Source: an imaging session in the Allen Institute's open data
# Fast motion quiets most inhibitory cells in visual cortex and drives a small, tightly knit group

A stronger stimulus might be expected to recruit more inhibitory neurons. In the upper layers of this mouse's primary visual cortex it did the reverse. When high-contrast stripes raced across the screen, 78% of 469 inhibitory neurons became less active. Most were busier in front of a blank grey screen.

Nineteen cells stood out against this decline. They lay between 220 and 290 µm deep, responded more as the stripes grew stronger and faster, and rose and fell together even when there was nothing to see. They look like the obvious cause of their neighbours' suppression, but the session supports that idea only in part.

## The circuit and the experiment

Cortical inhibition comes from several families of cells. Parvalbumin (PV) cells mostly inhibit the cell bodies of excitatory pyramidal neurons. Somatostatin (SST) cells inhibit their dendrites and also other interneurons. VIP cells inhibit SST cells and are inhibited in return. Further types populate layer 1. Imaging one family at a time has shown that VIP cells favour faint gratings and are suppressed by strong ones, whereas SST cells favour strong ones (Millman et al., 2020, eLife).

Here the calcium indicator jGCaMP8s was targeted to all inhibitory families at once, in a six-month-old male mouse, though it may reveal some better than others. Eight planes, each 400 µm square and 36 to 345 µm deep, were imaged about 11 times a second for an hour. The cells carry no molecular labels in these data, so every family name attached to them below is a guess.

The mouse had no task and was free to run, which it did 37% of the time. It saw 1,090 coarse drifting gratings in eight directions, each lasting two seconds and followed by one second of grey. Two 14-minute blocks varied contrast from 5% to 80% at a drift rate of 1 Hz. Two others held contrast at 80% and varied the rate from 1 to 15 Hz. Thirty trials were blank, and six minutes of grey divided the session in half. The logged stimulus times ran 20 seconds early and were realigned. The identity of each grating was inferred from its numbering and checked against the cells' responses, which cannot confirm absolute directions such as "vertical".

A response here is the change in fluorescence from just before a grating to its last 1.5 seconds. It is given in points, meaning percentage points of the cell's baseline fluorescence (% ΔF/F). "Fast" means 8 or 15 Hz, which is 200 or 375 degrees of visual angle per second.

## What the cells did

### 1. Contrast splits the population, and speed splits it again

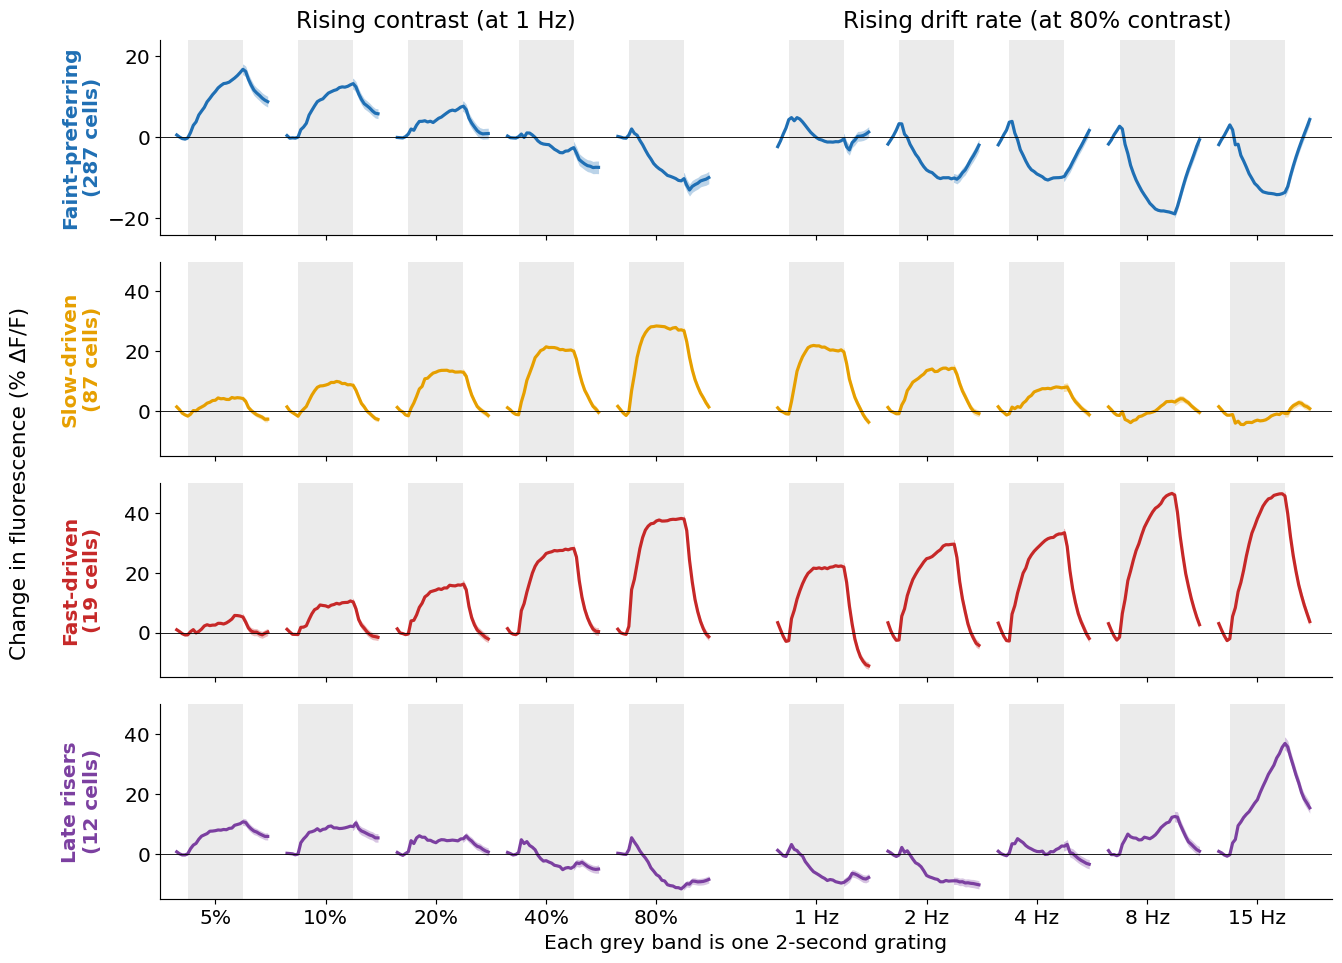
Contrast divided the cells unequally. A majority, 299 cells, responded more to faint gratings than to strong ones, and 106 did the opposite. The other 64 had no clear preference. About nine in ten preferences found in one half of the session kept their sign in the other half.

The figure shows four groups. The largest, 287 **faint-preferring** cells, rose by 12 points at 5% contrast and fell by 8 points at 80%, crossing over between 20% and 40%. These cells also rose on blank trials, by 5 points in the contrast blocks and about 20 in the drift-rate blocks, probably because they were recovering from earlier stimuli. Their suppression by strong gratings is therefore better established than their excitation by faint ones.

The cells that favoured strong gratings parted ways as the stripes sped up. In 87 **slow-driven** cells the average response shrank from 21 points at 1 Hz to nothing at 8 Hz, with some cells still rising and more falling. In 19 **fast-driven** cells it grew from 21 to 39 points. The fourth group, 12 **late risers**, favoured faint gratings but had a quirk described below. These groups are convenient divisions, and the first two shade into each other.

Fast gratings therefore left few cells excited. They significantly lowered 367 cells (78%), or about 320 when compared with blank trials, and raised 61 (13%). The pattern across cells was almost identical in two blocks half an hour apart (correlation 0.96). It held with the mouse still (378 cells lowered) and running (324). The surrounding mesh of inhibitory axons and dendrites dimmed too, but the cells were not simply borrowing its signal: 345 still fell when that background was subtracted in full.

The faint-preferring cells behave as VIP cells do in other work. Yet they make up 61% of this sample and extend through all the depths imaged, so they are unlikely to be VIP cells alone. As a group they also lacked the strong preference for front-to-back motion reported in VIP cells. With brief 2 Hz gratings, Bugeon et al. (2022, Nature) found that responsive PV and SST cells were almost always excited, while suppression occurred in VIP cells and two other families, Lamp5 and Sncg. Those families may supply much of the majority here. The longer and faster gratings may also suppress pyramidal cells enough that many kinds of interneuron lose their local excitation. No pyramidal cells were recorded, so this remains a guess.

### 2. The fast-driven cells form a local ensemble

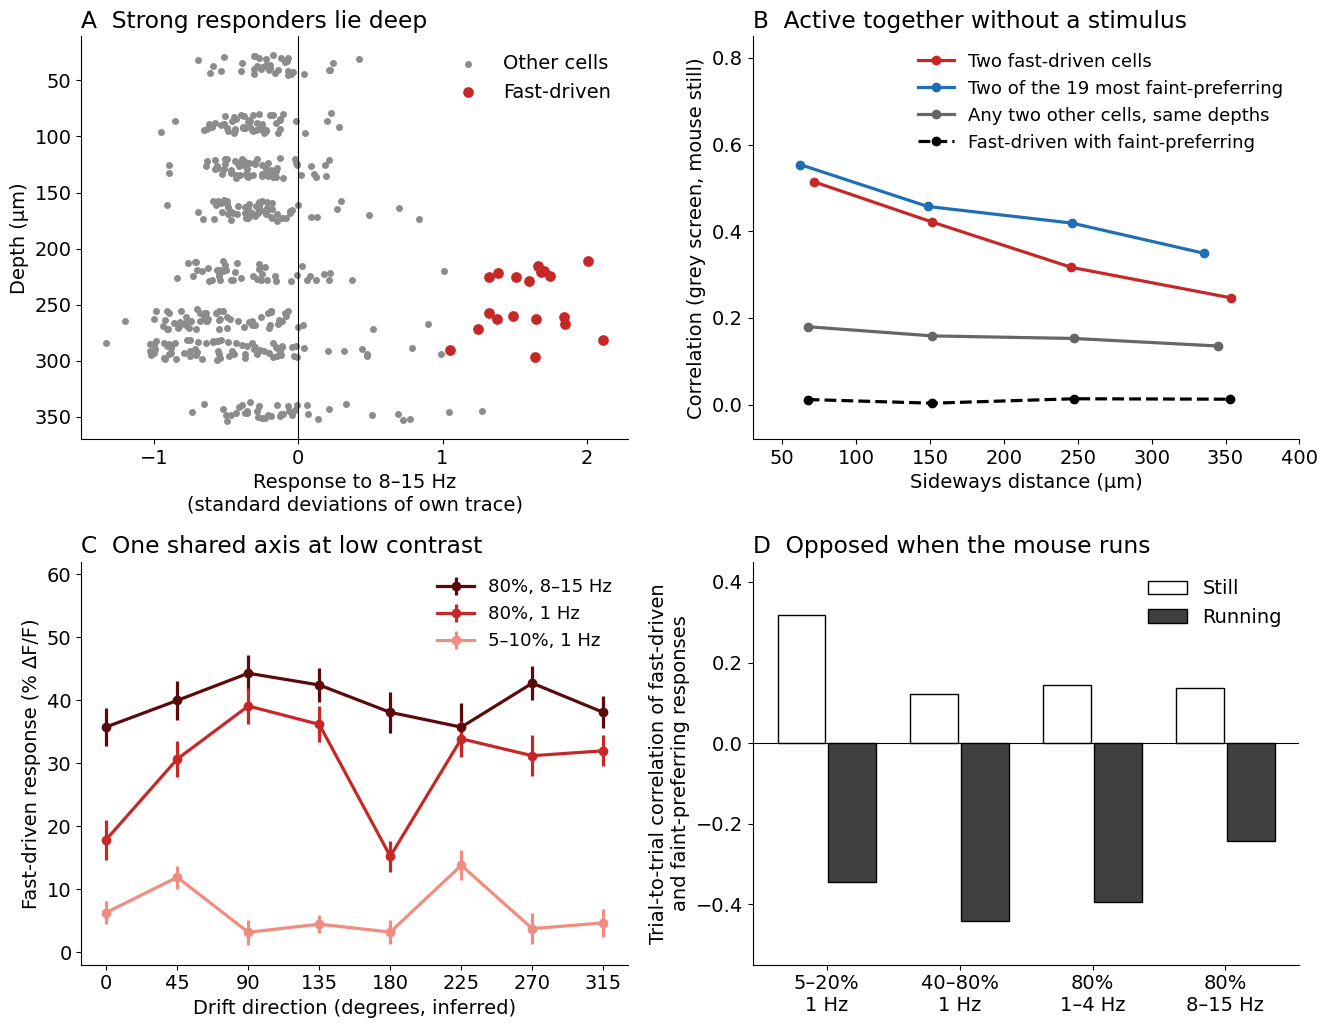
The fast-driven cells were singled out by their large responses to both fast and slow high-contrast gratings. Each half of the session, taken alone, picked out at least 18 of the same 19. As a group they rose on 99% of fast trials.

Depth played no part in choosing them, yet all lay in the three planes from 220 to 290 µm, roughly lower layer 2/3 (panel A). There they made up 9% of inhibitory cells. None of the 223 cells above them qualified. The lower border is less certain, because a few of the 40 cells at 345 µm came close.

They also acted together without a stimulus. On the grey screen, with the mouse still, pairs of fast-driven cells had an average correlation of 0.39, against 0.16 for other pairs at the same depths (panel B). The coupling weakened with distance, from about 0.5 within 100 µm to 0.26 beyond 300 µm. It was about as strong between planes as within one, and it survived heavier background subtraction. Only one pair lay close enough to be the same cell seen twice. During gratings, their trial-to-trial fluctuations correlated at 0.58, against 0.23 for the other pairs, once the effects of stimulus and running were set aside.

They were not the only close-knit group. At the same depths, the 19 cells that most favoured faint gratings were just as strongly coupled to one another on the grey screen (0.45). The 19 strongest slow-driven cells were not (0.14).

The fall with distance suggests that each fast-driven cell pools excitation from a broad local territory that overlaps with those of its neighbours. Electrical coupling could add to this. Their liking for high contrast and their response to running, described below, would suit SST cells, but the slow-driven cells share both traits. Other work has found two kinds of SST cell in this cortex, one strongly correlated with its neighbours and one not (Knoblich et al., 2019, Nature Communications). PV cells were also highly synchronous in that study and are an equally plausible identity for the ensemble.

### 3. At low contrast the ensemble shares one orientation

A cell that pools many inputs should care little about orientation. With fast gratings that was nearly true: the ensemble responded with 35 to 44 points in every direction (panel C above). With slow, strong gratings it responded about half as much to vertical stripes as to the other orientations, a bias present in all 19 cells.

With faint gratings it became selective. One oblique orientation, moving in either direction, evoked 13 points, while the other three averaged 4. Eighteen of the 19 cells preferred that same oblique. Because they fluctuate together, they are not 18 independent witnesses. However, the ensemble's bias exceeded that in shuffled trials (p < 0.001) and appeared in both contrast blocks. It was larger with the mouse still (16 against 4 points) than running (9 against 5).

The surrounding tissue did not share this preference, and the faint-preferring cells favoured the opposite oblique (16 against 10 points). One possible explanation is that weak stimuli reach the ensemble through a small, biased set of sensitive inputs, which strong stimuli then swamp. Whether the bias belongs to this patch of cortex, this mouse or this view of the screen is unknown.

### 4. The ensemble mirrors the majority on average, and trial by trial when the mouse runs

Across the ten combinations of contrast and drift rate, the fast-driven and faint-preferring groups were almost perfect opposites (correlation −0.96), although the way the groups were defined guarantees some of this. Their timing matched too. During fast gratings the ensemble reached half of its rise in about 0.5 seconds, and the majority reached half of its fall in the same time.

If the ensemble set the depth of suppression, its bigger responses should come with deeper suppression. Whether they did depended on what the mouse was doing (panel D above). Over 472 running trials, with stimulus and running speed accounted for, the two groups' responses correlated at −0.38, and the opposition appeared in both halves of the session. Over 530 still trials they varied weakly together (+0.18). At contrasts of 5–20% the values were −0.34 and +0.31. The opposition was least reliable for fast gratings, where all 217 trials together gave −0.01. On the grey screen, pairs drawn from the two groups averaged a correlation of 0.00, even when the cells were close together.

The opposition during running lay in the changes each grating evoked, not in the groups' absolute levels, and heavier background subtraction shifted the correlations in both states towards negative values. The pattern would fit a circuit in which shared excitation and mutual inhibition roughly cancel, with running tipping the balance towards competition. The data are equally compatible with a third party, in cortex or upstream, that drives one group and suppresses the other.

### 5. A dozen cells escape suppression at the highest speed

The late risers, in the bottom row of the first figure, looked like ordinary faint-preferring cells in the contrast blocks. Strong gratings at 1 or 2 Hz lowered them by 7 points. At 15 Hz they reversed and rose by 24 points, three times their response at 8 Hz.

The rise was slow. It reached half its final height after about 0.9 seconds and was still climbing when the grating ended. The cells were scattered from 36 to 345 µm deep, eight of them above 200 µm. Cells chosen for this behaviour in either half of the session all rose at 15 Hz in the other half. The mouse did not speed up on those trials, and the rise reached 19 points while it stood still.

A preference for faint stimuli thus does not guarantee suppression by a very fast one. These cells may receive a separate input that is sensitive to flicker and builds up over seconds. An arousal signal too subtle to move the wheel is another possibility.

### 6. Each grating leaves a mark on the next

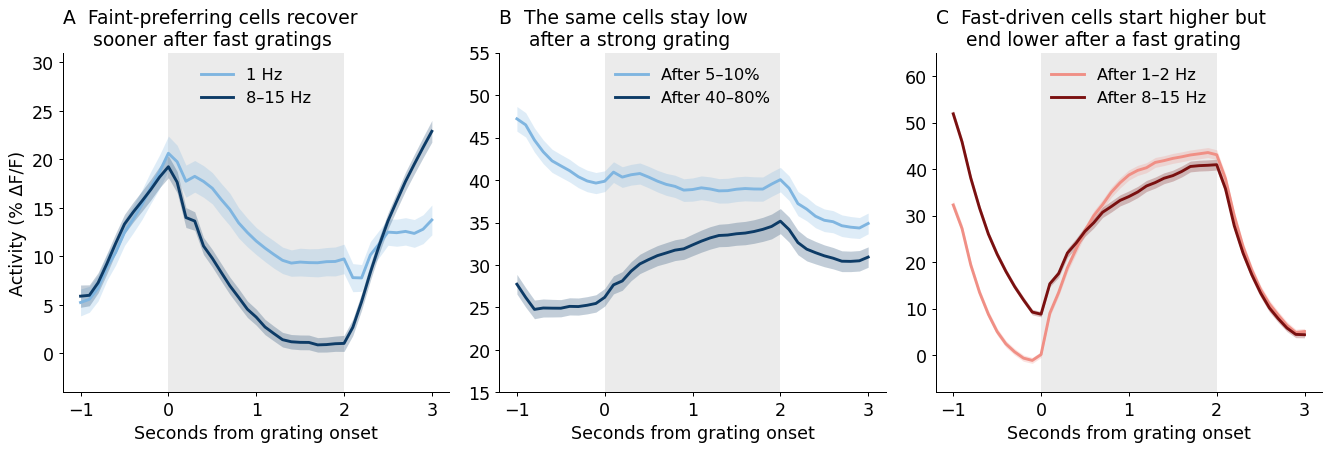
The deepest suppression was the quickest to lift (panel A). With the mouse still, fast gratings pushed the faint-preferring cells down to 1 point above baseline, and 0.8 seconds after the grating ended they were back at 19. A 1 Hz grating lowered them only to 10, but it ended with a further brief dip, and they recovered only to 13. Lingering calcium cannot make the lower trace overtake the higher one. Slow gratings may leave behind a longer-lasting inhibition or fatigue of excitatory input, whereas fast ones may suppress the cells only while they last.

The effect of slow, strong gratings reached into the next trial (panel B). After 40–80% contrast, faint-preferring cells began the next grating 15 points lower than after 5–10%. They were still 6 points lower in its final second. Some of this could be the slow decay of the calcium signal.

In the fast-driven cells, the carry-over changed sign (panel C). After a fast grating they began the next trial 13 points higher than after a slow one, but finished it 4 points lower, about a tenth of their activity. All 19 cells shifted in this direction, and the effect appeared in both blocks. This looks like mild adaptation in the cells or their inputs.

History also explains an oddity in the first figure. The same 80%, 1 Hz grating lowered the faint-preferring cells by 8 points in the contrast blocks and by nothing in the drift-rate blocks. The cells ended at about the same level in both cases, but in the drift-rate blocks they started out already suppressed.

### 7. Running lifts the majority but only amplifies the ensemble

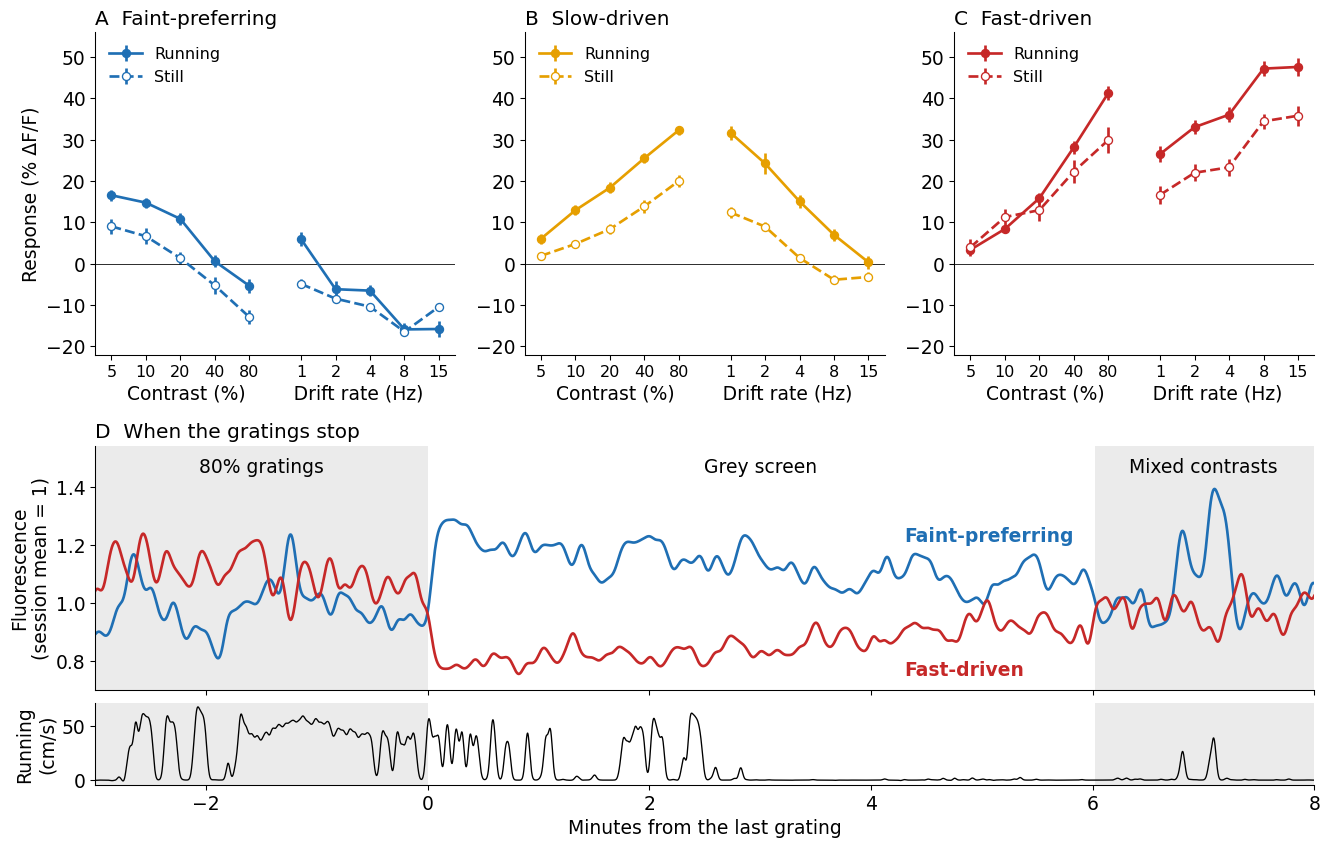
Running raised activity in 410 of the 469 cells and lowered it in 26, but it acted differently on each group (panels A to C). In faint-preferring cells it lifted the level between gratings from 20 to 36 points and doubled the response to faint gratings, from 8 to 16. It did not protect them from fast gratings, which lowered them by 13 points at rest and 16 during running. In slow-driven cells it doubled the response to strong 1 Hz gratings, from 15 to 32 points, while doing little on the grey screen.

The fast-driven cells gained nothing from running between gratings, on the grey screen or, on average, at low contrast. Their response to fast gratings, however, grew from 35 to 47 points. Running seems to multiply a visual drive that must already be strong, perhaps by boosting the pyramidal cells that feed them. SST cells show this dependence on visual input in other work (Pakan et al., 2016, eLife; Dipoppa et al., 2018, Neuron).

### 8. A grey screen is an active state for most of these cells

When the gratings stopped at mid-session, the two groups traded places (panel D). The faint-preferring cells climbed to a plateau in about four seconds, with the mouse running at the time, and stayed high for minutes. Counting only times when the mouse was still, 81% of all cells were brighter on grey than during the high-contrast blocks. The typical faint-preferring cell was 27% brighter, and the typical fast-driven cell 17% dimmer.

Over the six minutes the gap between the groups narrowed by more than half. The mouse also stopped running in that time, so fading arousal and recovery from adaptation cannot be separated. Bleaching alone would not do it, since the fast-driven cells grew brighter. The majority appear to have a standing drive that strong stimulation holds down, and one second of grey between gratings is too short for them to recover fully.

## What this suggests

In this one patch of cortex, the stimulus changed which cells supplied inhibition. Grey screens and faint patterns engaged a broad majority that closely followed running. Slow, strong patterns shifted activity to about a quarter of the cells. Fast patterns concentrated it in a small minority, led by one coordinated ensemble.

Fewer active interneurons need not mean less inhibition of pyramidal cells, since a few cells with wide-ranging axons could supply a great deal. The working guess is that the fast-driven cells are a subset of SST or PV cells that restrains the local network during rapid, large-scale motion. Molecular identification would test the first half of that guess. Silencing them during fast gratings, with the mouse running and still, would show whether their neighbours' suppression depends on them.

